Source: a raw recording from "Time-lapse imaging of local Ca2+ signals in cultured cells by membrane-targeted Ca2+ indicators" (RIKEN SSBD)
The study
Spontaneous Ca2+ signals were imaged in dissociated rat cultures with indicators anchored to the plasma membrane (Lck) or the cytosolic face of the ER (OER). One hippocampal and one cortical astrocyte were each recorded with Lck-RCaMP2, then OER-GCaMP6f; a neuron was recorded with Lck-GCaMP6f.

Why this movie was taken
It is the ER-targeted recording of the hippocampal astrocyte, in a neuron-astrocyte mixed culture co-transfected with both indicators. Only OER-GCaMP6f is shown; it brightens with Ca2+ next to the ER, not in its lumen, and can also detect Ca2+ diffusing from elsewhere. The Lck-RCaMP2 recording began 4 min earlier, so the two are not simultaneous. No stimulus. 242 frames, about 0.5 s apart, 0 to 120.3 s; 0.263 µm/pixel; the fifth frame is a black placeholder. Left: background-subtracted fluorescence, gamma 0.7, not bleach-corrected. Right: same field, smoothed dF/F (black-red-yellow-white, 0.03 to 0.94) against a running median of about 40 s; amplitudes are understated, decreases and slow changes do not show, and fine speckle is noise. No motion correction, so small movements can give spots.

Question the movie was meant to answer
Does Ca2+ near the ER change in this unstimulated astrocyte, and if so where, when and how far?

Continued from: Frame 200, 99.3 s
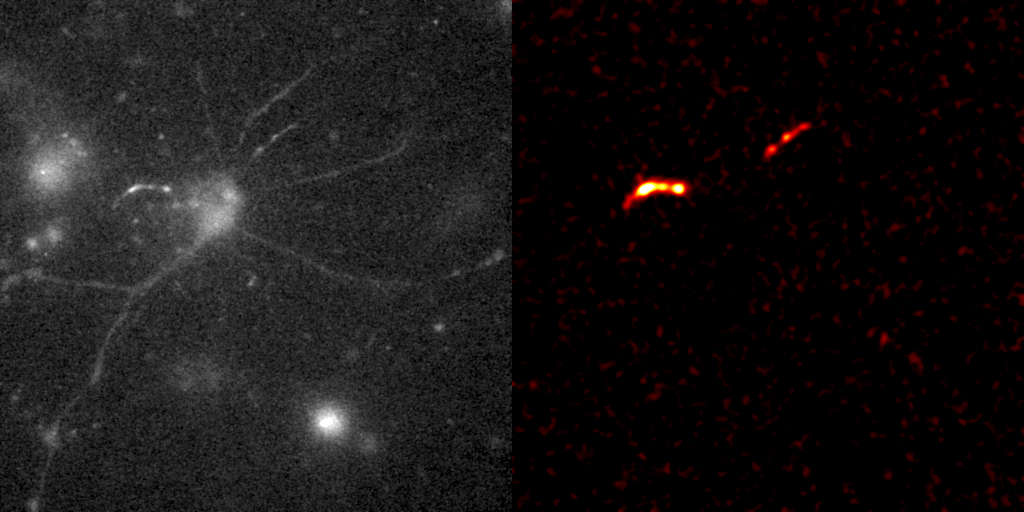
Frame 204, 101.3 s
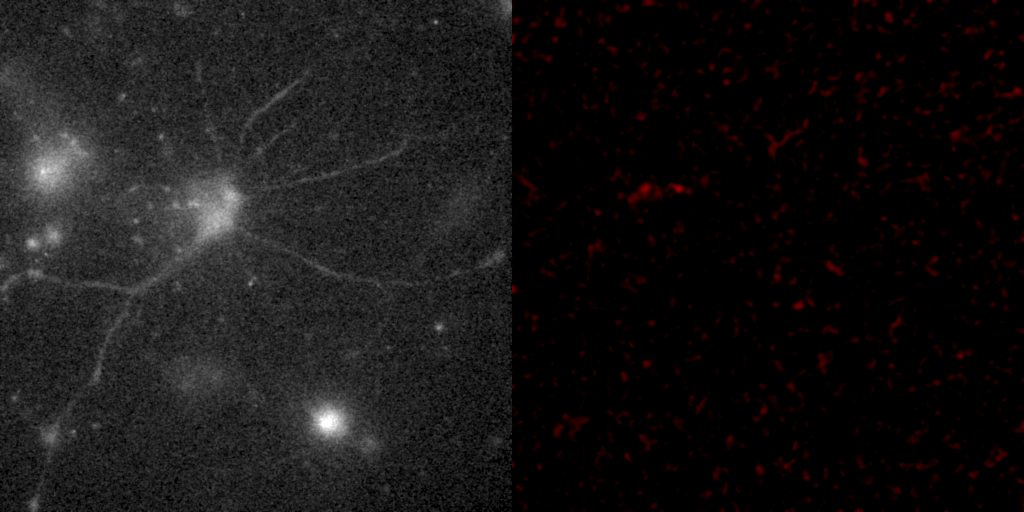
The astrocyte is clearing Ca2+ from the ER surface at both sites, each already near rest by 101.3 s, about 2.5 s after onset. In the strand near the soma, OER-GCaMP6f dimmed in place without extending. Its somaward peak faded faster than its outer one, which may mean more release or slower removal at the outer site. SERCA uptake and extrusion again fit.

In the beaded process the beads dimmed together, with no clear advance beyond the stretch already active at 99.3 s; a faint outer trace at 100.3 s is near noise. Release there had therefore probably ended, leaving the remaining Ca2+ to be removed where it stood.

A third rise, about 7-9 µm long, peaked at 99.8 s some 50 µm from the soma and was gone by 100.8 s. It lies on the side branch of the long process that the membrane-marker recording of this cell traces, and whose far end fired at 77.4 s, so it belongs to this astrocyte. The soma stayed quiet.

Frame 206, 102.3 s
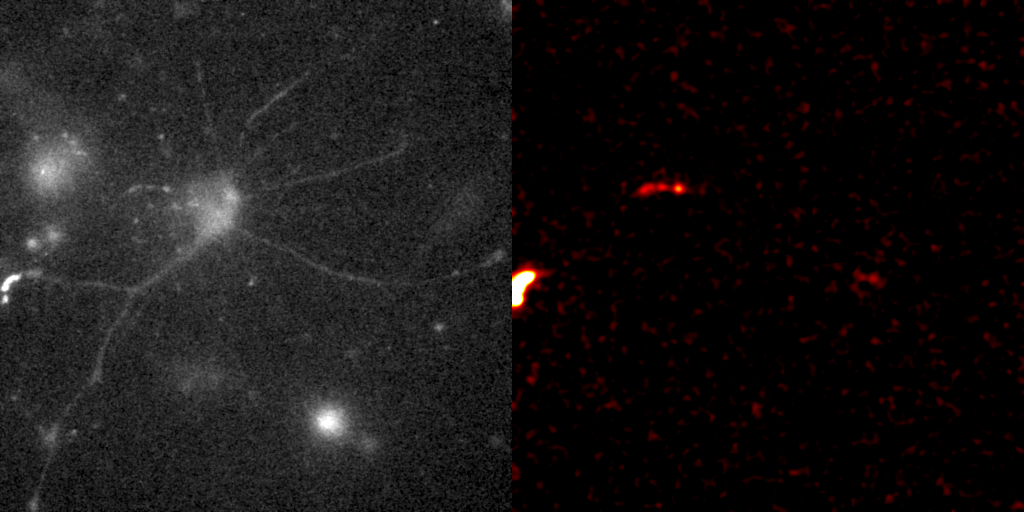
The astrocyte has fired a strong Ca2+ rise near its ER at the far end of the upper branch, while the strand near the soma responds again. The branch end was silent at 101.3 s. OER-GCaMP6f then lit two spots along about 7 µm at 101.8 s, which merged into a saturated stretch of some 12 µm by 102.3 s. The separate spots fusing as they brighten fit neighbouring IP3 receptor clusters recruiting one another, though Ca2+ entry remains possible. The rise touches the field edge, so it may have begun outside.

The strand had nearly cleared, yet brightened again at 101.8 s, about 3 s after its first onset. This time its somaward bead is the stronger, whereas the first response began in the outer part; the gap between the peaks then filled as that bead dimmed. Enough store Ca2+ and available channels evidently remained for a second response, if release is the source, so long lulls need not reflect refractoriness.

A faint rise in the middle of the long process, active at 45.4-46.4 s, is near noise. The soma stays quiet.

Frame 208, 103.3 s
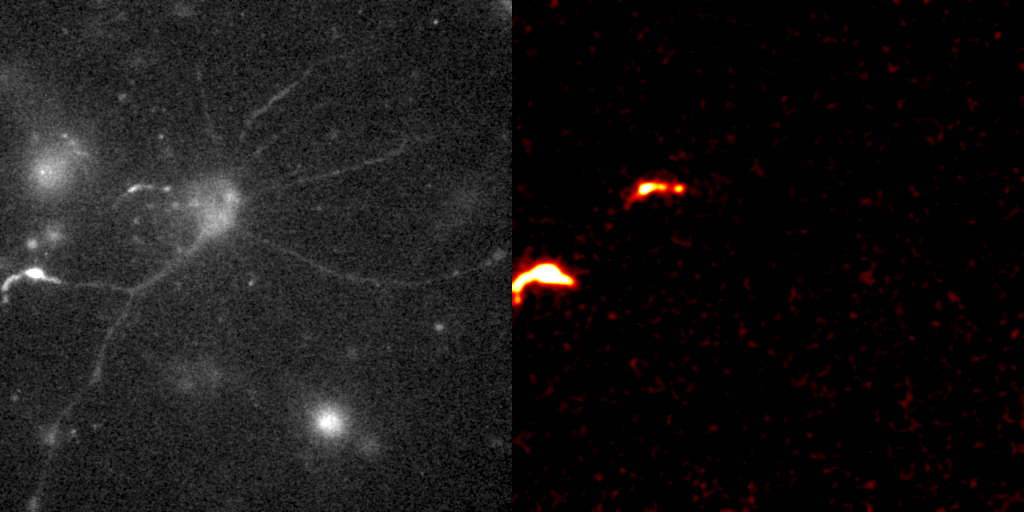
The astrocyte is carrying the upper-branch Ca2+ rise toward its soma as a travelling wave. The OER-GCaMP6f front advanced about 3-5 µm in each 0.5 s step, roughly 9 µm/s, and by 103.3 s lay about 17 µm short of the fork. The swelling behind it has become the strongest site while the field-edge end dims. That moving peak fits regenerative release, with IP3 receptor clusters recruited in turn and SERCA and extrusion clearing Ca2+ behind, better than diffusion from one source; staggered entry remains possible. Unlike the beaded-process wave and the inner arm of the bent-tip rise, this front has not yet clearly slowed.

The strand near the soma strengthened, its peak shifting from the somaward bead to the outer one and its signal reaching a few µm farther outward. Its first response spread the opposite way, so either end of the strand can lead. The second response is now nearly as bright as the first, so its stores, if they are the source, were not depleted.

The faint rise in the middle of the long process lasted a second frame, then faded, making a small real event more likely. The soma stays quiet.

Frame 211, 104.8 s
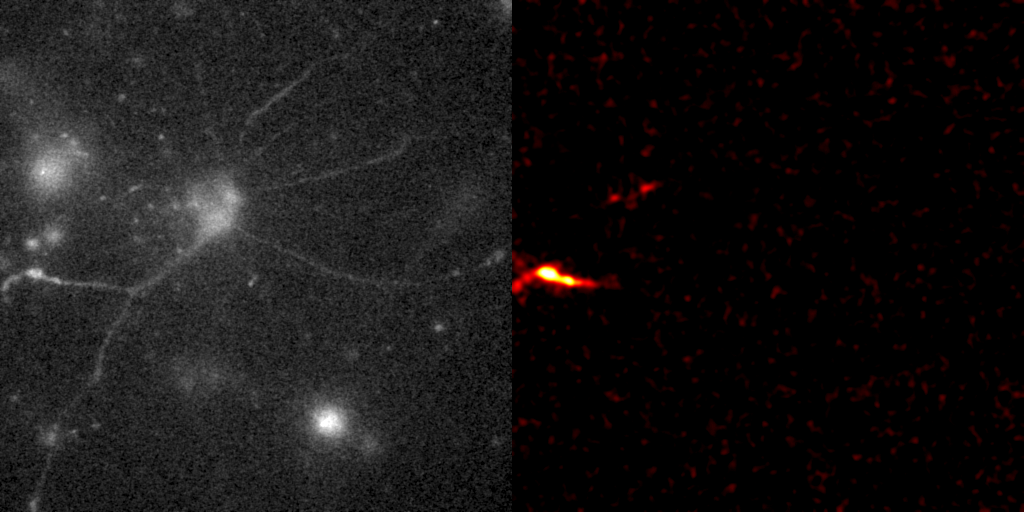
The astrocyte's somaward wave in the upper branch is losing strength as it nears the fork, while the strand beside the soma clears. The OER-GCaMP6f front gained only about 3-4 µm per 0.5 s step, roughly 7 µm/s, and its leading few µm are now faint, some 6-7 µm short of the fork. The saturated stretch shrank back toward the swelling even as this dim tip advanced, so release at the front is probably weakening and Ca2+ diffusing ahead may account for much of the last advance. This wave too is now slowing, as the beaded-process wave and the inner arm of the bent-tip rise did.

Behind the front, the field-edge end faded first. The swelling and a spot just somaward of it lasted longest, consistent with SERCA and extrusion clearing the older part of the wave while release continued at these sites.

In the strand, the somaward bead faded before the outer peak, repeating the order in which its first response faded. A small spot a few µm beyond its outer end is just appearing, and may be a late, local rise. The soma and fork stay quiet.

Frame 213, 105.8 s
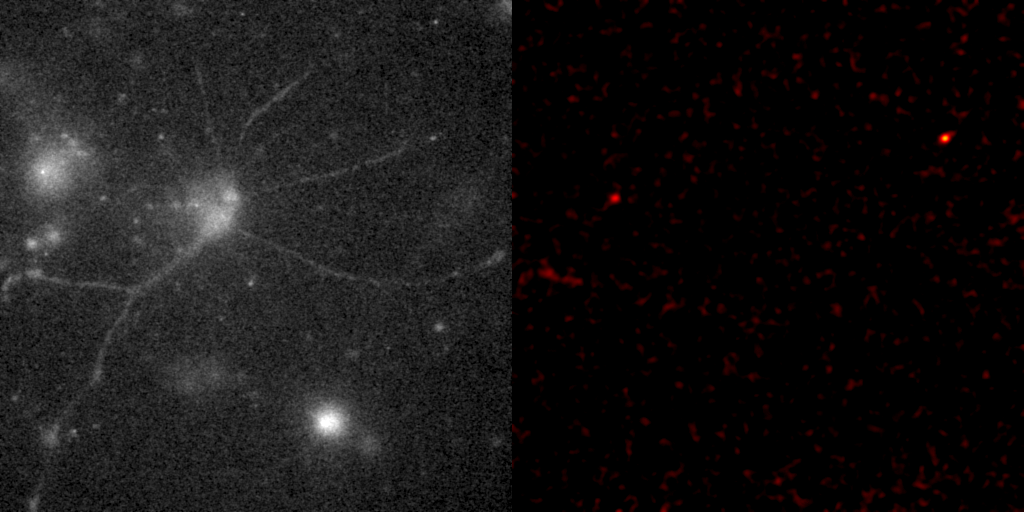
The astrocyte's somaward wave has failed before reaching the fork, and the upper branch is clearing Ca2+ from the ER surface quickly. By 105.3 s OER-GCaMP6f had dropped from saturated to weak along the whole active stretch, and the faint leading tip had sunk into noise. By 105.8 s only a trace remained around the swelling, about 4 s after onset. Collapse of the leading edge without further advance suggests its last few µm held mainly diffusing Ca2+, with too little to trigger release from the next IP3 receptor clusters. Like the halted beaded-process wave, it stopped within its process and left the fork and soma out of the event, while SERCA and extrusion remove the remainder.

The strand beside the soma is quiet except for the small spot just beyond its outer end, which peaked at 105.3 s and then weakened. It sits on a resting punctum but stayed in place and followed the strand's own response, so a delayed local rise is likelier than movement. A new spot about 8 µm beyond the bend lies on the thin filament there and also fired at 68.4-70.9 s in exactly the same place, so it too is probably a small Ca2+ rise.

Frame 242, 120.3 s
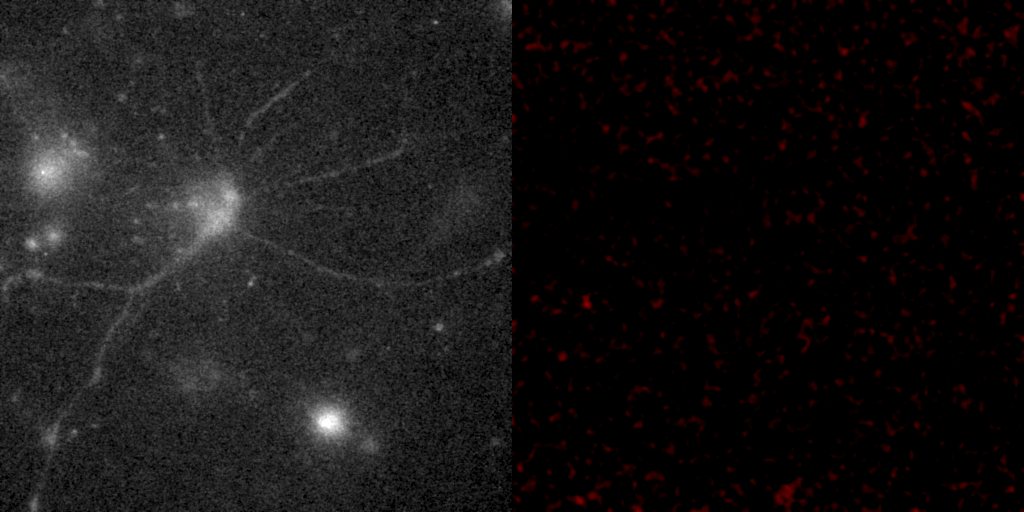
The astrocyte ends the recording near rest after a few last small Ca2+ rises near its ER. The upper branch was clear by about 107 s. At 106.3-106.8 s the activity beyond the bend reached a second fixed spot about 6 µm farther out, also active at 69.9-71.4 s, while the bent-tip stretch itself stayed quiet. At 109.3-109.8 s OER-GCaMP6f brightened along about 8 µm of the side strand beside the lower branch, which had flashed at 34.9 s. At 110.8-111.8 s a weak rise followed on the fine offshoot between soma and upper branch that fired at 59.9 s. Nothing organised followed for the last 8 s; spots at 120.3 s are no stronger than speckle over empty background. The lull may reflect less input or lower IP3, or chance.

Overall, Ca2+ near the ER does change without stimulation: in events lasting from under a second to a few seconds, in many separate process segments, often repeating at the same sites. Some spread tens of µm but slowed and stopped short of a soma that showed no rise. Local IP3 receptor release ended by SERCA and extrusion fits best, but this sensor cannot exclude Ca2+ entry.

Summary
The astrocyte, without added stimulation, raises Ca2+ near its ER in brief, local events that begin in its processes. OER-GCaMP6f was at rest at 0.0 s. The lower-branch end (3.0 s) and beaded process (5.5-9 s) fired first, then several sites at 16-27 s, including the fork and lower-branch end together at 25.0 s. Stronger activity came at 31.4-35.9 s: the lower branch, bent tip and beaded process fired, and a wave ran somaward through the beads and stopped. Only small rises followed (37.4, 45.4, 59.9 and 65.4 s) until a run through at least five processes at 68.4-79.9 s. The bent-tip process fired again at 88.4-91.3 s, and another cluster came at 98.8-106.8 s, including an upper-branch wave that failed before the fork. The cell ended near rest after small rises at 109-112 s.

In astrocytes generally, IP3 receptors release ER Ca2+ regeneratively, and SERCA and extrusion remove it; spontaneous signals in fine processes can also depend on Ca2+ entry or mitochondria [PMC8216559]. Release probably explains the moving fronts here, but was not tested.

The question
Yes: Ca2+ near the ER changes, in nearly forty detectable rises across most visible processes and several fine ones barely seen at rest. Sites include the beaded and bent-tip processes (34.4 s), the middle of the long process (72.9 s), the end of its side branch (77.9 s), the upper-branch end and near-soma strand (102.3 s), and the lower branch (31.4 s). Rises lasted from about 0.5 to 4 s and were clustered; the longest gap between clear events was about 13 s. They ranged from spots of a few µm to about 30 µm, and somaward fronts stopped before the soma.

The movie answers where and when clearly, for one cell, but how far only partly, because some events touch the field edge and one thin filament may belong to a neighbour. The soma showed no clear rise, although its bright baseline and the running median could hide small or slow ones. The movie does not separate ER release from Ca2+ entry.

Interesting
1. Two somaward waves slowed and stopped (beads 32.9-35.9 s, upper branch 101.8-105.8 s), as did the inner arm of a bent-tip rise that began mid-process and spread both ways (88.4-91.3 s). Local IP3, ER content or receptor density may fall below what relay needs. The stopping is clear; the cause is a guess. Uncaging IP3 ahead of a front, with IP3 receptor staining afterwards, would test it.

2. The near-soma strand fired again about 3 s after its first onset, nearly as strongly and in the opposite direction. Stores and channels, if they are the source, can recover fast or were only partly used, so lulls may reflect lost drive. I am confident of the repeat, less of the strand's ownership. A luminal ER Ca2+ sensor and paired uncaging would test this.

3. Separate sites often started in the same frame (25.0, 32.9, 59.9, 72.9, 98.8 s) with the soma quiet. Nine pairs more than 15 µm apart did so, against three to four expected when onset times are jittered. That favours shared input over chance, but it is one cell and a few events. In slices, such signals persisted in TTX but fell when vesicle filling was blocked [PMC7170846], so TTX, bafilomycin and receptor blockers, with simultaneous neuronal imaging, would test it.

